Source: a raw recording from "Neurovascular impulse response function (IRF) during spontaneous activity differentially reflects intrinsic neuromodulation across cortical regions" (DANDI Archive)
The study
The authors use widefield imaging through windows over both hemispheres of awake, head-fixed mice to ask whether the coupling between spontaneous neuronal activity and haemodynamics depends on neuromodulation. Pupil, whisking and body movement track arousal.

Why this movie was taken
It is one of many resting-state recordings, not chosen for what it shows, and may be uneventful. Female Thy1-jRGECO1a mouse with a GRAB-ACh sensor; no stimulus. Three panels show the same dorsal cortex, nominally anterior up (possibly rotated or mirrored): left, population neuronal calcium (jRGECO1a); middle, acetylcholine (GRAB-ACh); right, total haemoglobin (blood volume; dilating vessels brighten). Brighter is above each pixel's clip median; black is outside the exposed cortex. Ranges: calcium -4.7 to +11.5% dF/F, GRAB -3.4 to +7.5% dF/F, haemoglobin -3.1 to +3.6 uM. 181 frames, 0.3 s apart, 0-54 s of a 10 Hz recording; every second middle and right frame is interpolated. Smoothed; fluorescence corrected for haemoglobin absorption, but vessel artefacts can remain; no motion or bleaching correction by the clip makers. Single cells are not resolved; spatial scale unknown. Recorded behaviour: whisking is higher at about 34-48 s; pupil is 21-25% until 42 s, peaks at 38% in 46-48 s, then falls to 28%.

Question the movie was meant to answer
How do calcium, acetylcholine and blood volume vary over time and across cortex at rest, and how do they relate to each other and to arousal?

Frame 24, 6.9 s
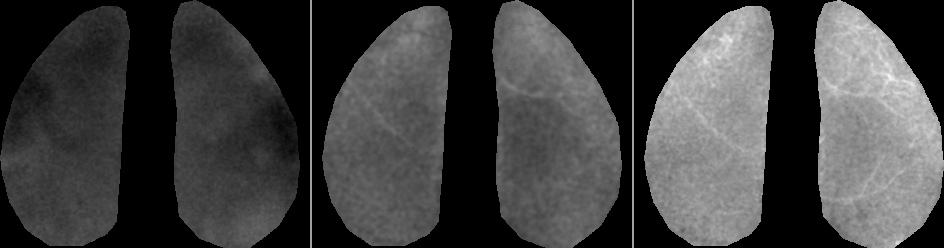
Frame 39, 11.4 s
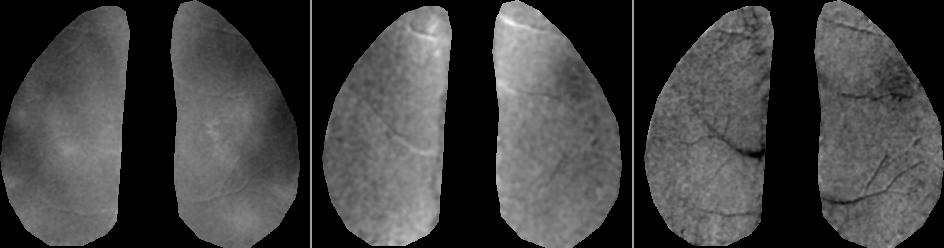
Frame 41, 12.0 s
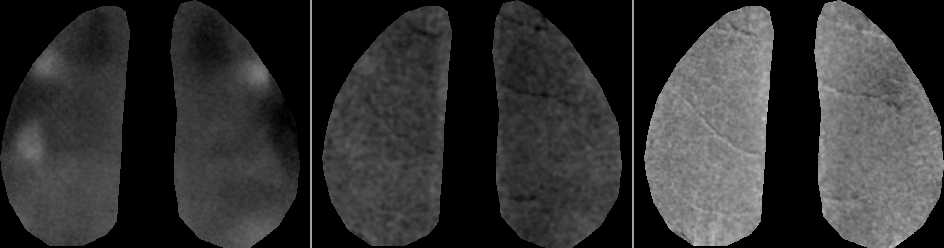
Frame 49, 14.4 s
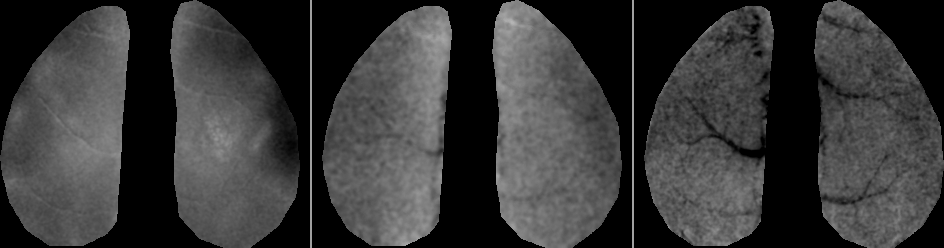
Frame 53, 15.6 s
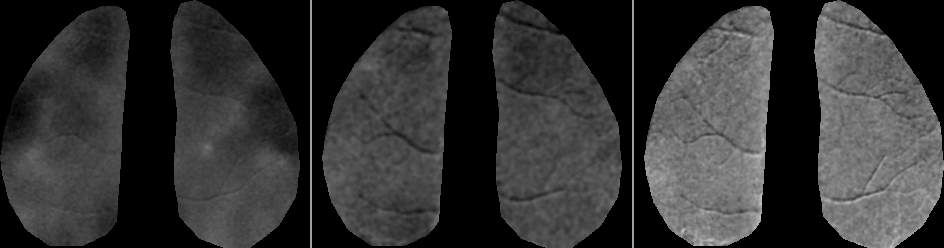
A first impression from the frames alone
Frontal GRAB-ACh flips sign with a central-versus-lateral calcium axis, even with a small pupil. Seen: frontal GRAB-ACh is low, often as a dark right anterior wedge, when calcium is lateral or anterolateral (3.0, 4.5, 16.8, 18.3, 21.6, 52.2, 54.0 s; 29.1 s with an added left central core). It is raised when calcium is central and medial (11.4, 14.4, 19.8 s, weakly at 50.7 s). Exceptions: at 22.5 and 25.8 s strong central bursts occur with low right frontal GRAB. The notes treat the calcium alternation and the GRAB swings mostly separately. Haemoglobin does not fully explain the pairing: at 16.8 s blood and GRAB are both low, and at 50.7 s the right frontal patch brightens while blood is near median. Inference: small cholinergic fluctuations may accompany switches between a lateral and a central network state within quiet rest. A shared movement, breathing or correction artefact could also create the pattern.

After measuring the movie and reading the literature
Frontal acetylcholine signal flickers with central cortical bursts
In a resting mouse an acetylcholine sensor signal brightened with about half of the brief bursts of activity in central cortex (4 of 8 while the pupil was small); this positive link recurred in 4 of 5 acetylcholine clips from 2 of 3 mice, but the proposed see-saw between central and side cortex was clear in only 2 of 5 clips.

Untested or adverse points first. No inert-sensor movie, raw frames or frame-rate behaviour were available, so neither the cause nor the chemical identity of the signal is tested. The proposed axis is clear in only 2 of 5 acetylcholine clips, and in the quiet period only 4 of 8 central-burst frames carry a raised sensor signal, with 5 of 9 raised frames lacking a central burst.

What is seen: using only the measured odd frames, frontal GRAB falls as lateral-minus-medial calcium rises, r=-0.56 over the clip and -0.51 in the small-pupil first 33 s. Haemoglobin, vessel and edge regressors leave -0.57 and -0.58. It holds over eight ROI choices and four detrending widths. The two ends are unequal: medial calcium carries it (+0.49), lateral calcium alone does not (-0.06). Lateral-only frames are low in 5 of 5 cases here but 1 of 5 in the other acetylcholine clips. The 'dark frontal wedge' is partly display: the 34-48 s bout raises the median there.

Across clips, central calcium and frontal GRAB are positively linked in 4 of 5 acetylcholine recordings, from 2 of 3 mice, and not in the one norepinephrine recording. Mouse 153 shows nothing (0 of 8 bursts) and turns negative after regression. In three of the four other acetylcholine clips lateral calcium is also positively linked. Run 40, from the same mouse, gives the opposite index sign without detrending. A frontal excess repeats in only one of four.

The reading I favour, at about 45%, is a shared arousal or small-movement event that recruits central cortex and a broad acetylcholine rise together. Frontal GRAB follows binned whisking, but central calcium at rest does not, so this is inference. Motion or shared haemoglobin correction remains a serious rival: central bursts coincide with abrupt haemoglobin dips and vessel sharpening, although dropping such frames leaves -0.41 and the calcium, sensor and blood maps of four selected events differ. Smoothing and interpolation do not explain the correlation; 0.6 s sampling can miss pulses.

Positive calcium-acetylcholine coupling at rest is already reported by this lab (PMC11177117), and twitch-linked acetylcholine, larger in prefrontal than auditory cortex, is reported with GFP controls (PMC13251989). Lohani et al. 2022 could not be opened and the source paper was not found. What remains is a clip-level detail, central rather than lateral partnership. A bidirectional network switch is not established.

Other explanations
1. Movement or haemoglobin-correction artefact supplies much of the pulse amplitude (30%). For: single-frame medial calcium deviations go with HbT dips (-0.62), vessel contrast (-0.70), edge (-0.56); the 11.4 s pulse falls to the local minimum within 0.6 s; GRAB deviations go with edge in 57 and 53 (-0.66, -0.65). Both fluorescence channels share the authors' Hb correction. Against: pulses also occur with HbT raised (6.6, 24.0 s); residual single-frame coupling 0.54; Ca and GRAB maps differ; median implied decay about 1.1 s, though 5 of 13 pulses (0.38) retain under 45% after 0.6 s.
2. True lateral/central network switch with bidirectional acetylcholine change (8%). For: lateral-only frames low 5 of 5 quiet, lateral given medial p=0.040-0.049, whole clip with Hb terms -0.36, p=0.001. Against: 1 of 5 such frames elsewhere; no other movie has a significant negative lateral term; in 33 it is positive (+0.28, p=0.014).
3. jRGECO1a crosstalk into green (7%): this lab reports 3-9% (PMC11177117). Against: GRAB is largest in front where calcium change is small.
4. Chance or clip-specific state for the axis itself (10%): clear in 2 of 5 ACh clips.
Display zero explains some of the dark wedge, not the correlation.

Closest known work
Nearest opened: PMC11177117, same lab, jRGECO1a + GRAB-ACh3.0 widefield: high spontaneous calcium-ACh correlation in secondary motor cortex; 3-9% crosstalk. Same: sensors and positive coupling. Differs: no central/lateral comparison in the passages read.
PMC13251989 (opened): GRAB-ACh photometry; ACh rises with brief facial twitches at rest, more in prefrontal than auditory cortex, absent in GFP controls. Same: brief resting pulses, frontal emphasis. Differs: no simultaneous calcium map.
PMC10238096 (opened in part): cholinergic axons carry a broadly coordinated behavioural-state signal. Differs: axons, no cortical calcium map.
Lohani et al. 2022 (PMC10661869), nearest by title, could not be opened; seen only as cited.
Left as new: only the map-level detail that the calcium partner is central rather than lateral, clear in 2 of 5 ACh clips.

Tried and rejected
Listed frames at face value: five interpolated. Blood volume as whole explanation: frontal HbT vs frontal GRAB 0.09 (quiet 0.20, ns); pixelwise regression does not remove the link. Global calcium: partial -0.52 to -0.58. Frontal specificity as a general claim: 1 of 4 other ACh clips, reversed in 33. Lateral-burst averages: 2 events, too few. Burst-minus-1.2-s map in 40 went the opposite way with 8 events, against the pattern there.
Could processing create it? Interpolation was removed by using odd frames; a constant median shifts zero but not correlation; 0.8-1.5 px smoothing is far below ROI size; detrending matters in 40 (sign changes) but not the main clip. GRAB sampled each 0.6 s aliases fast calcium and can miss pulses. Shared Hb correction and uncorrected motion could create part of it and are not excluded. ROIs were fixed by geometry and then varied, but tests are not corrected for multiple comparison.

